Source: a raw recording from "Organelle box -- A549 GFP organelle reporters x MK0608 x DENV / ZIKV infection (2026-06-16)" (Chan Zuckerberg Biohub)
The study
Live A549 human lung adenocarcinoma cells, each well with one GFP organelle marker and one mCherry virus reporter, are imaged with or without dengue or Zika virus, in the antiviral MK-0608 (blocks viral genome replication) or its solvent DMSO.

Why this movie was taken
It is one of 8 fields of well B5, uninfected with 30 uM MK-0608, a control for the drug without virus; fields may overlap and are not independent replicates. Other wells are uninfected with DMSO, or Zika-infected with DMSO or drug. Top left: GFP-TOMM20 (mitochondrial outer membrane), a maximum projection that may not span the whole cell depth. Top right: label-free phase, one plane. Bottom left: mCherry pAL17, a ZIKV translocation sensor; from general knowledge, such sensors are anchored in the endoplasmic reticulum and move to the nucleus when cut by viral protease. Bottom right: merge, GFP green, mCherry magenta. Spinning-disk confocal, 0.353 µm per pixel. Only 4 frames, at 0, 6, 12 and 18 h after the first, so events between frames are unseen. Fixed contrast, gamma 0.7, bright parts can saturate; no bleaching, drift or focus correction.

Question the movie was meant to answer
Without virus but with the drug, what do the mitochondria, the sensor's distribution and the cells look like over 18 h, and does anything change?

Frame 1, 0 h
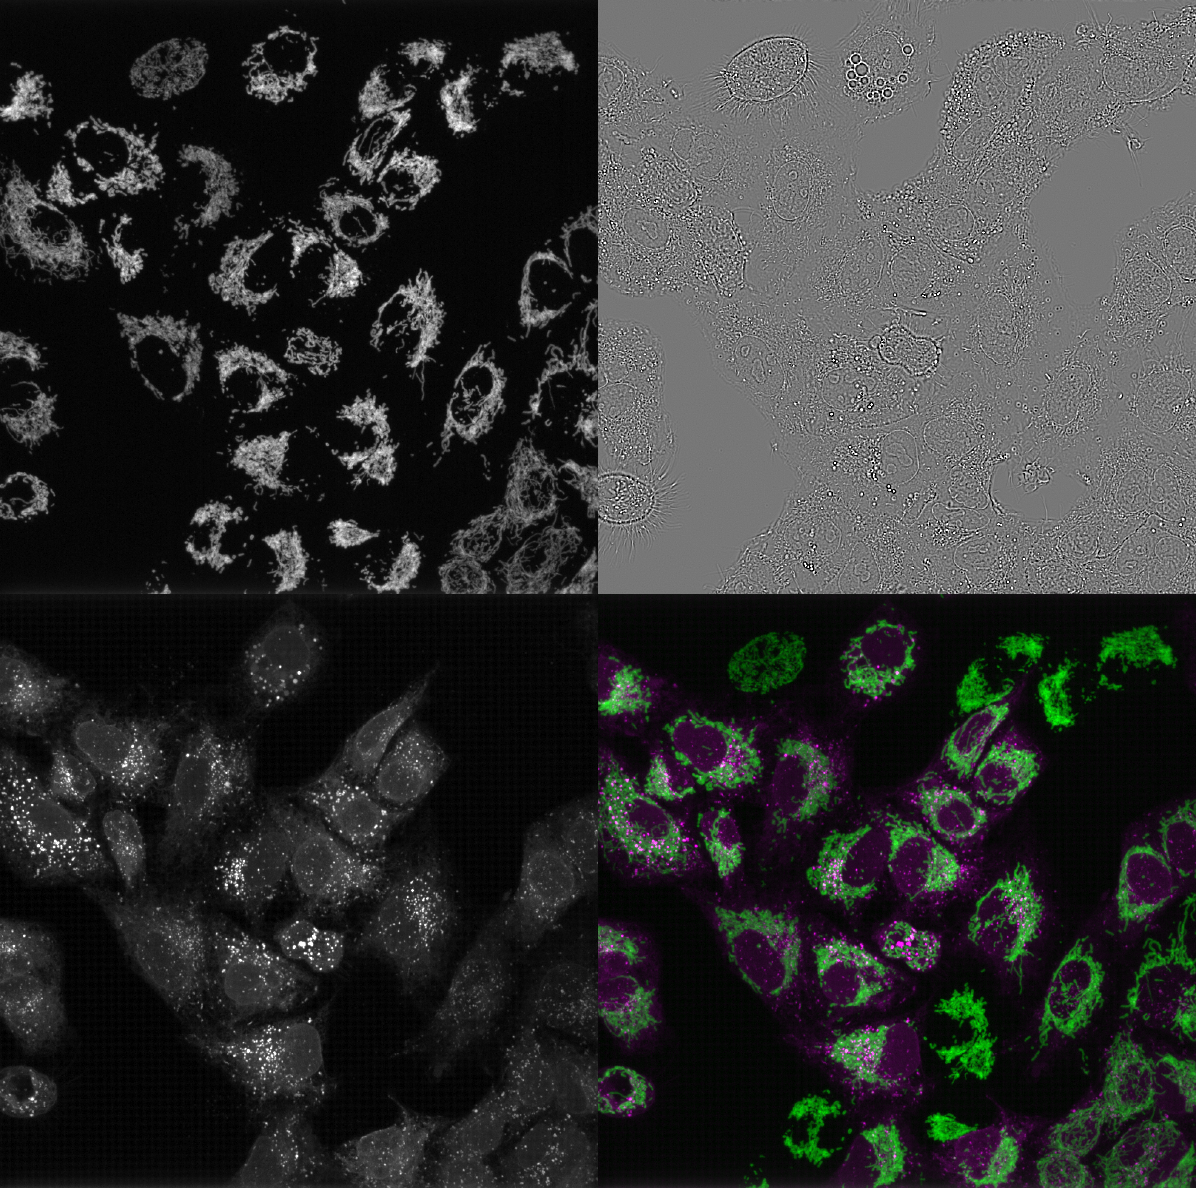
These are A549 lung carcinoma cells, whose mitochondria form a dynamic network that fuses, divides and travels along microtubules. GFP-TOMM20 marks the outer membrane. The mCherry sensor is expected to sit on the ER until viral protease cuts it and its reporter moves to the nucleus, as in a related reporter (PMC9640912). With no virus, any change must come from the drug, the cell cycle, culture or imaging. Mitochondria are a sensible place to look, because 2'-C-methyl ribonucleotides related to MK-0608 are used by mitochondrial RNA polymerase in vitro and stop its transcripts (PMC3499576).

Most cells are spread and look viable, in a patchy layer with open space. Their mitochondria are mostly short to long tubules, around the nucleus or capped to one side. Several cells are probably dividing: a sensor-negative cell rounded on retraction fibres has mitochondria scattered throughout its body; a second, at the field's edge, has a dark centre in its sensor signal; and a small two-lobed cell with large sensor puncta and short mitochondria in both lobes looks caught in cytokinesis. One spread cell holds vacuoles up to about 4 µm across.

The sensor is undetectable in several cells. Elsewhere it is diffuse, often rims the nucleus as an ER protein should, and forms bright perinuclear puncta, perhaps lysosomes, where mCherry can persist (PMC3931630). Many nuclei already carry faint signal, as bright as the cytoplasm or brighter, so nuclear mCherry alone cannot mean infection.

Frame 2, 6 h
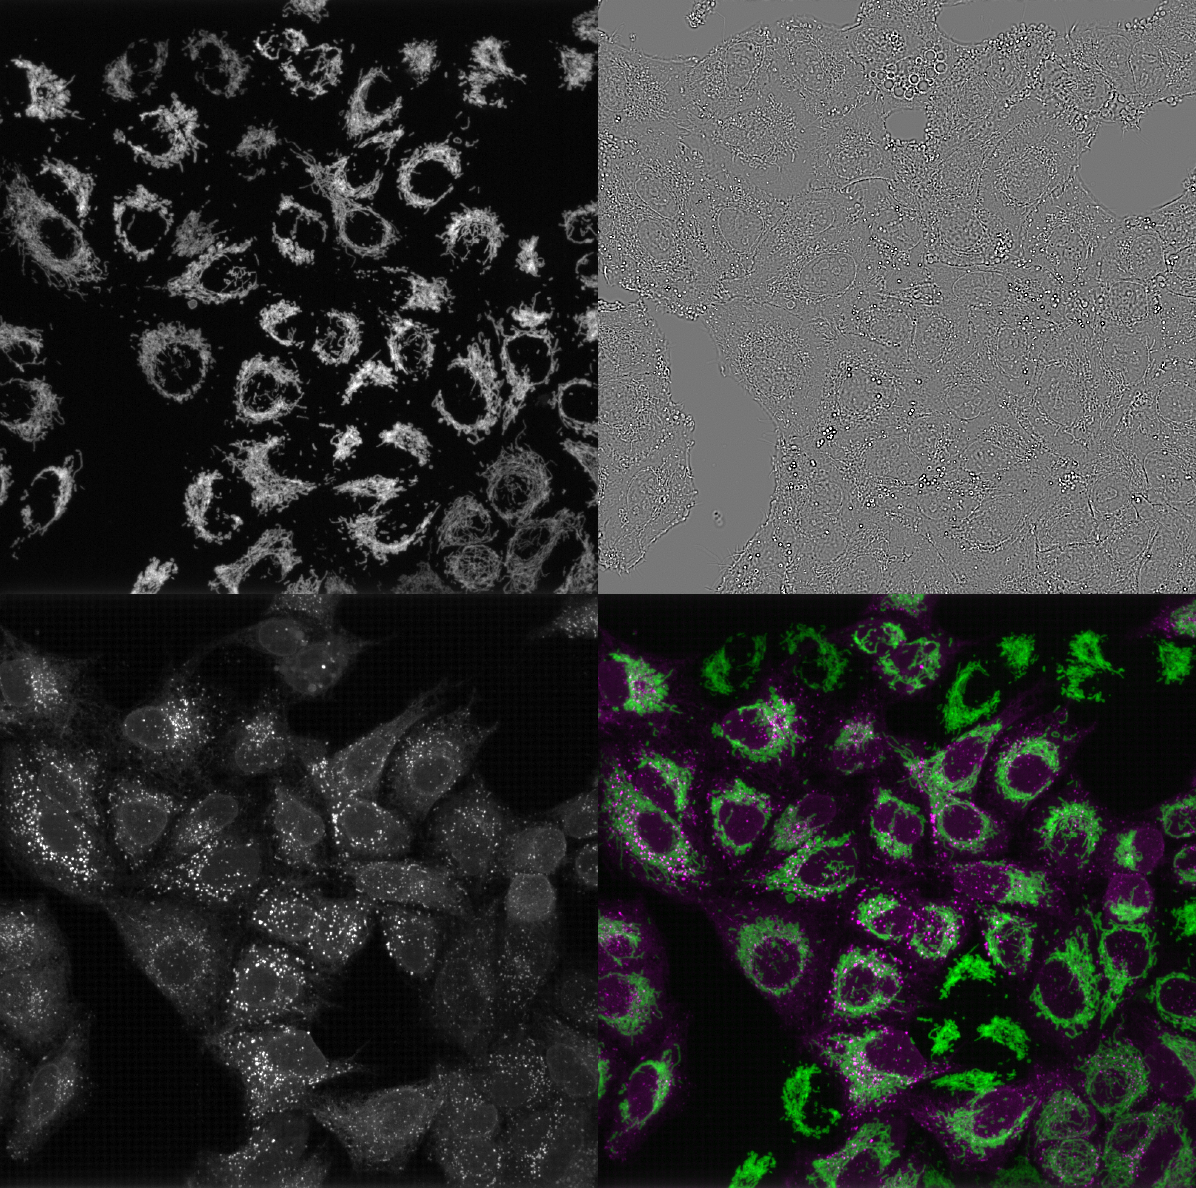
The A549 population keeps dividing and spreading in the drug. Where the sensor-negative rounded cell stood, there are now two spread cells with equally dim TOMM20 and no detectable sensor, most likely its daughters, so mitosis probably finished and the scattered mitochondria regathered around each nucleus. The two-lobed cell has been replaced by two neighbouring cells, both rich in sensor puncta and each with its own perinuclear mitochondria, as expected if cytokinesis finished and the puncta were shared. The rounded cell at the edge has also gone, with a spread cell in its place. The vacuolated cell has apparently become a pair, most of the vacuoles lying in one member. Cells are more numerous, and cell-free area has fallen from about 18% to 10% of the field, through division and probably some migration.

Mitochondria remain tubular and perinuclear, with no general fragmentation or swelling. This argues against gross early toxicity, but TOMM20 is nuclear-encoded and cannot report mitochondrial transcription directly. The sensor remains diffuse and punctate, with faint nuclear signal as before and no population-wide nuclear shift.

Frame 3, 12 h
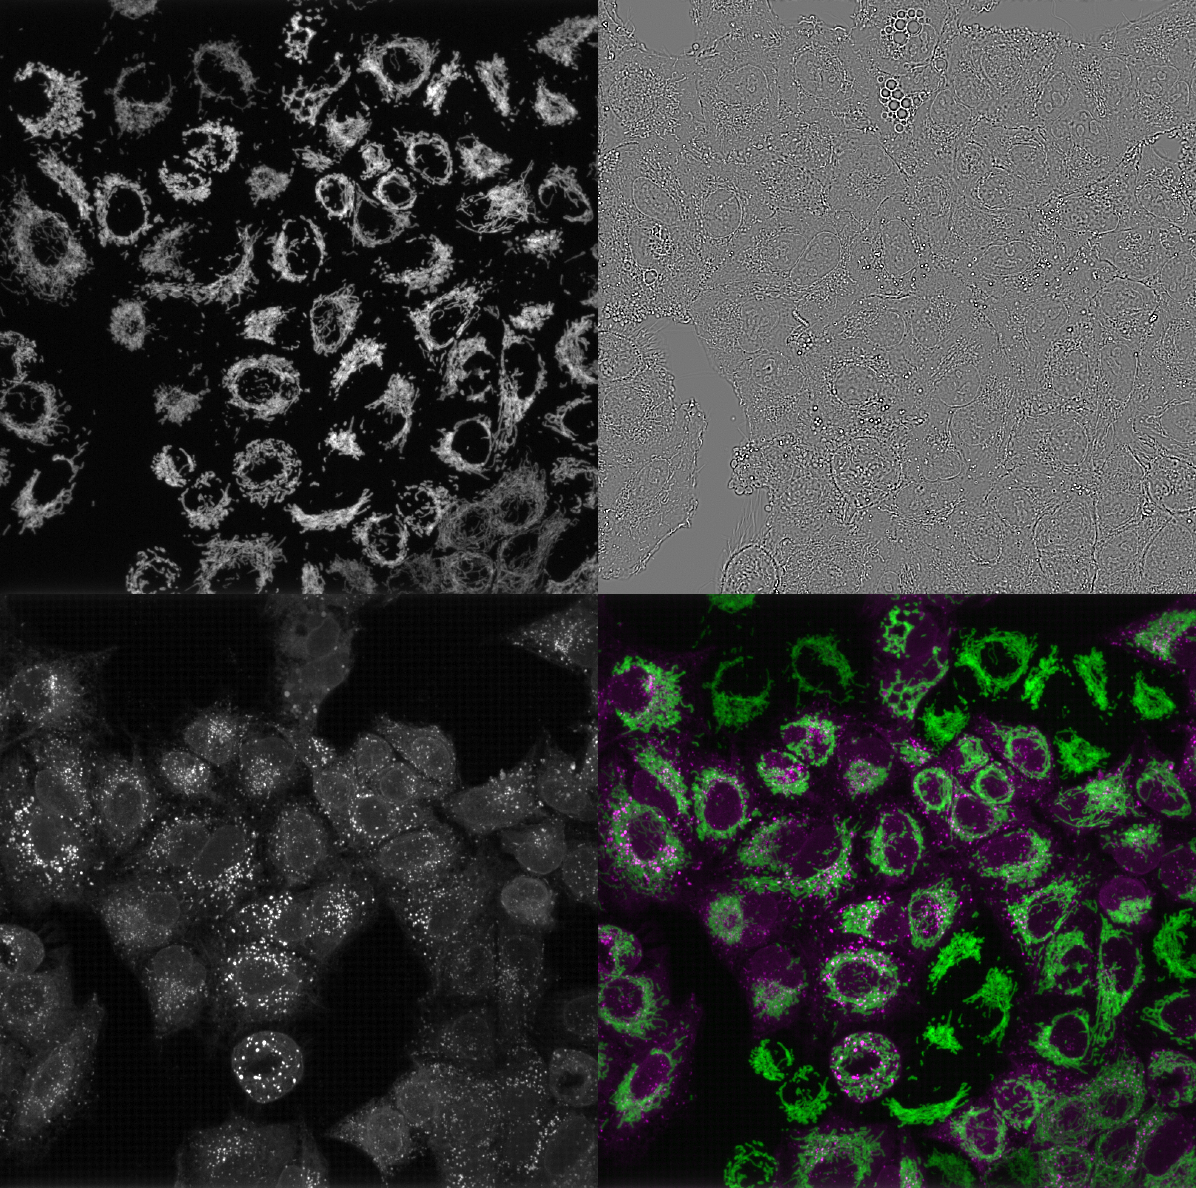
The A549 cells keep cycling after at least 12 h in the drug. Four are now rounded and probably in mitosis. One lacks detectable sensor and is ringed by retraction fibres. The other three, one of them rich in bright puncta and two at opposite edges of the field, carry sensor around a dark centre, probably condensed chromosomes excluding mCherry. In the two with the clearest mitochondria, these lie as short pieces around the cell body, fitting the fragmentation known to share mitochondria out at mitosis (PMC8595210) rather than drug damage. Elsewhere, a large spread cell beside the left-hand gap has been replaced by two smaller ones with similar sensor levels, and other close pairs are probably daughters too.

Spreading and division have cut cell-free area to about 5% of the field. In the vacuolated pair the two nuclei still lie side by side, while each cell now has its own vacuole cluster on the far side, with mitochondria squeezed between the vacuoles in an open mesh. This remains a local oddity with no clear cause.

Interphase mitochondria stay tubular and perinuclear, without general swelling, and the sensor shows no population-wide nuclear shift. Neither division nor gross mitochondrial form is visibly blocked, though slower growth would need the DMSO wells to detect.

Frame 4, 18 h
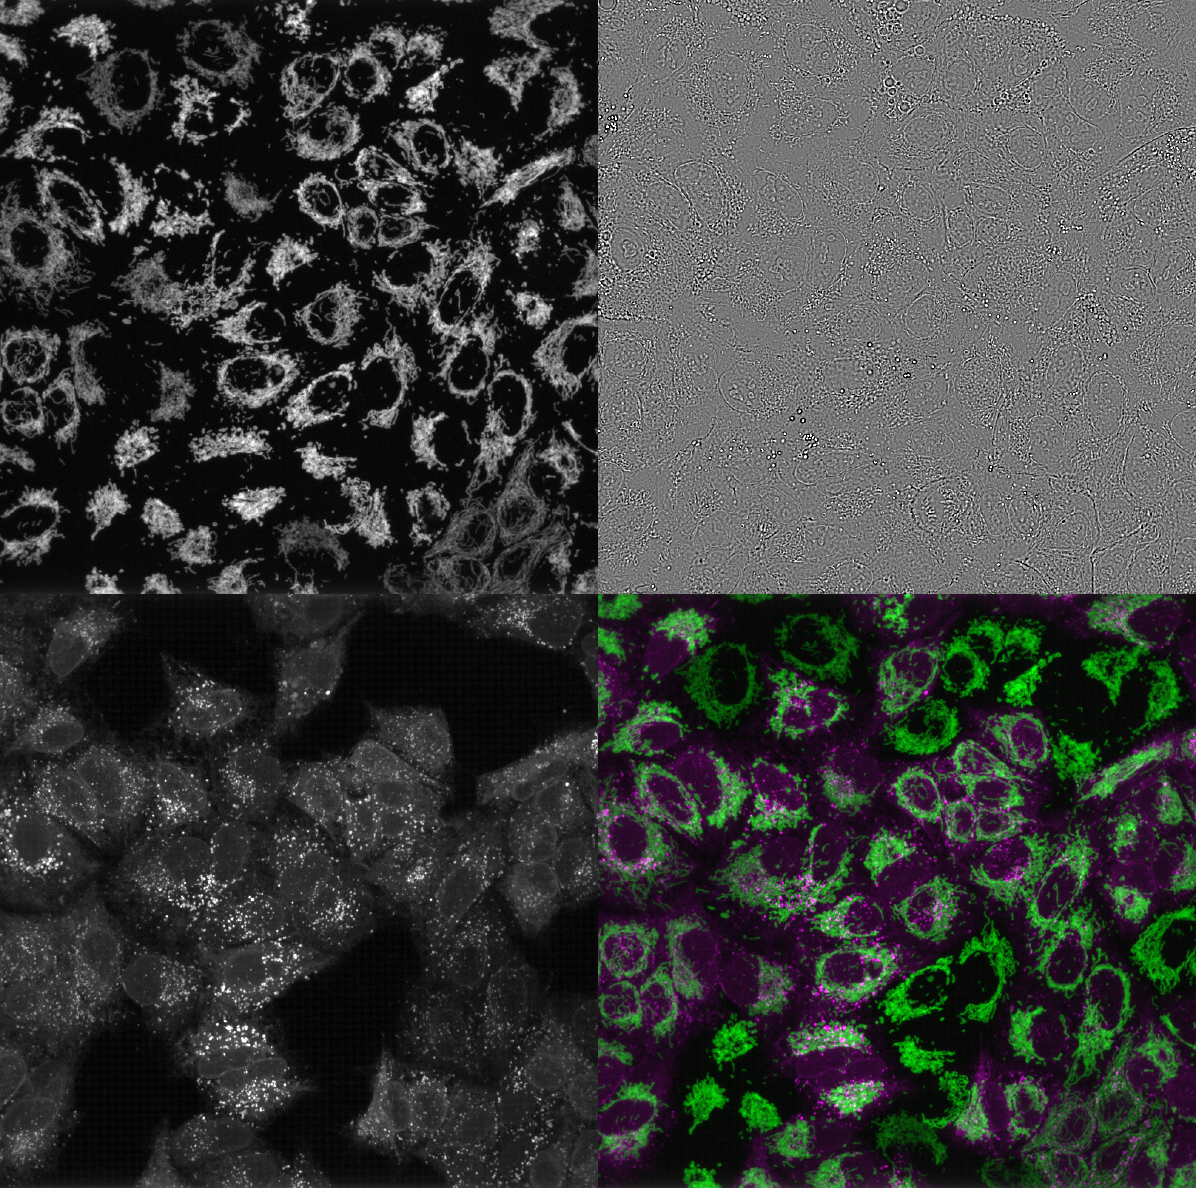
The A549 cells complete divisions and close the layer after at least 18 h in the drug. The rounded cell rich in sensor puncta has been replaced by two flat neighbours, both carrying bright puncta, with mitochondria capped on their far sides. These are very likely its daughters, which supports the mitotic reading. The other three rounded cells have also given way to spread cells; at the left edge these include close neighbours that may be daughters. A new sensor-negative cell shows two comb-like bodies either side of a clear zone in phase, possibly anaphase chromosomes. No cell-free gap remains in phase, through division and probably spreading.

Mitochondria look shorter and plumper in some interphase cells, with hollow, ring-like outlines, while a dim TOMM20 group keeps thin tubules. Across the field, though, their apparent width and their free ends per length have barely changed since 0 h, and similar plump forms occur in uninfected DMSO cells at 18 h. This is therefore cell-to-cell variety or a slight change, with no sign that the drug causes it.

The vacuolated cells persist. The lower one now has fewer and smaller vacuoles beside a nucleus encircled by mitochondria, so vacuoles may have shrunk or been lost, while its partner still holds a cluster. The sensor shows no population-wide nuclear shift, as expected without viral protease.

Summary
A549 mitochondria form a dynamic network that normally gathers around the nucleus and is dispersed and shared out at division. GFP-TOMM20 marks its outer membrane. At 0 h the cells form a patchy layer with mostly tubular mitochondria. The sensor is diffuse and punctate, often rims the nucleus, is faintly nuclear in many cells and undetectable in others. Two rounded cells are probably mitotic and a small two-lobed cell is probably in cytokinesis. By 6 h spread cells occupy all three places, as pairs in two of them.

At 12 h four more cells are rounded. By 18 h two flat cells, very likely daughters, have replaced the sensor-rich one, and spread cells stand where the others were. Cell-free area falls steadily, from about 18% of the field at 0 h to 10%, 5% and none; the dark areas remaining in the sensor channel hold sensor-negative cells. Interphase mitochondria stay largely tubular and perinuclear, with some shorter, plumper or ring-like ones at 18 h but little change in average width or free ends.

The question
Largely answered for gross form. With drug but no virus, cells survive, apparently divide and close the layer over 18 h, with no obvious wave of death (all frames; mitosis best at 0, 12 and 18 h). Mitochondria neither collapse nor fragment measurably. The same measure did rise in a Zika-infected DMSO field, where many mitochondria look fragmented by 12 to 18 h. Uninfected DMSO cells also show plump mitochondria at 18 h and fill their gaps over a similar time, so nothing here points to a drug effect, though one DMSO field with a missing 6 h frame cannot exclude a small one. The sensor varies between cells but shows no population-wide nuclear shift in any frame, unlike that infected field, where most nuclei are bright by 12 to 18 h. Because nuclear signal is present from 0 h, uninfected cells set a non-zero baseline. TOMM20 does not report respiration or mitochondrial transcription.

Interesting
First, a patch of TOMM20-dim cells near the lower right corner persists in all frames with thin tubules. Expression is probably heritable within clones, and high TOMM20 might itself alter shape. I am confident of the patch, less so of the link: mitochondria there look about 12% thinner than elsewhere, which brightness and crowding could produce, and have only slightly fewer free ends. Sorting cells by GFP level and measuring tubules, with untagged cells stained by antibody, would test it.

Second, the vacuolated cell at 0 h appears as a vacuolated pair at 6 and 12 h, with mitochondria squeezed between vacuoles at 12 h. By 18 h one member has fewer, smaller vacuoles while the other still holds a cluster. Vacuolation may be tolerated, inherited and partly reversible, though the lineage is only moderately certain. Lysosome, macropinosome and lipid dyes with frequent imaging would identify the vacuoles.

Third, bright sensor puncta persist through probable mitosis and appear in both likely daughters twice, at 6 h and at 18 h. They may be lysosomes storing mCherry; sharing is likely, identity a guess. LAMP1 co-labelling and lineage tracking would test this.

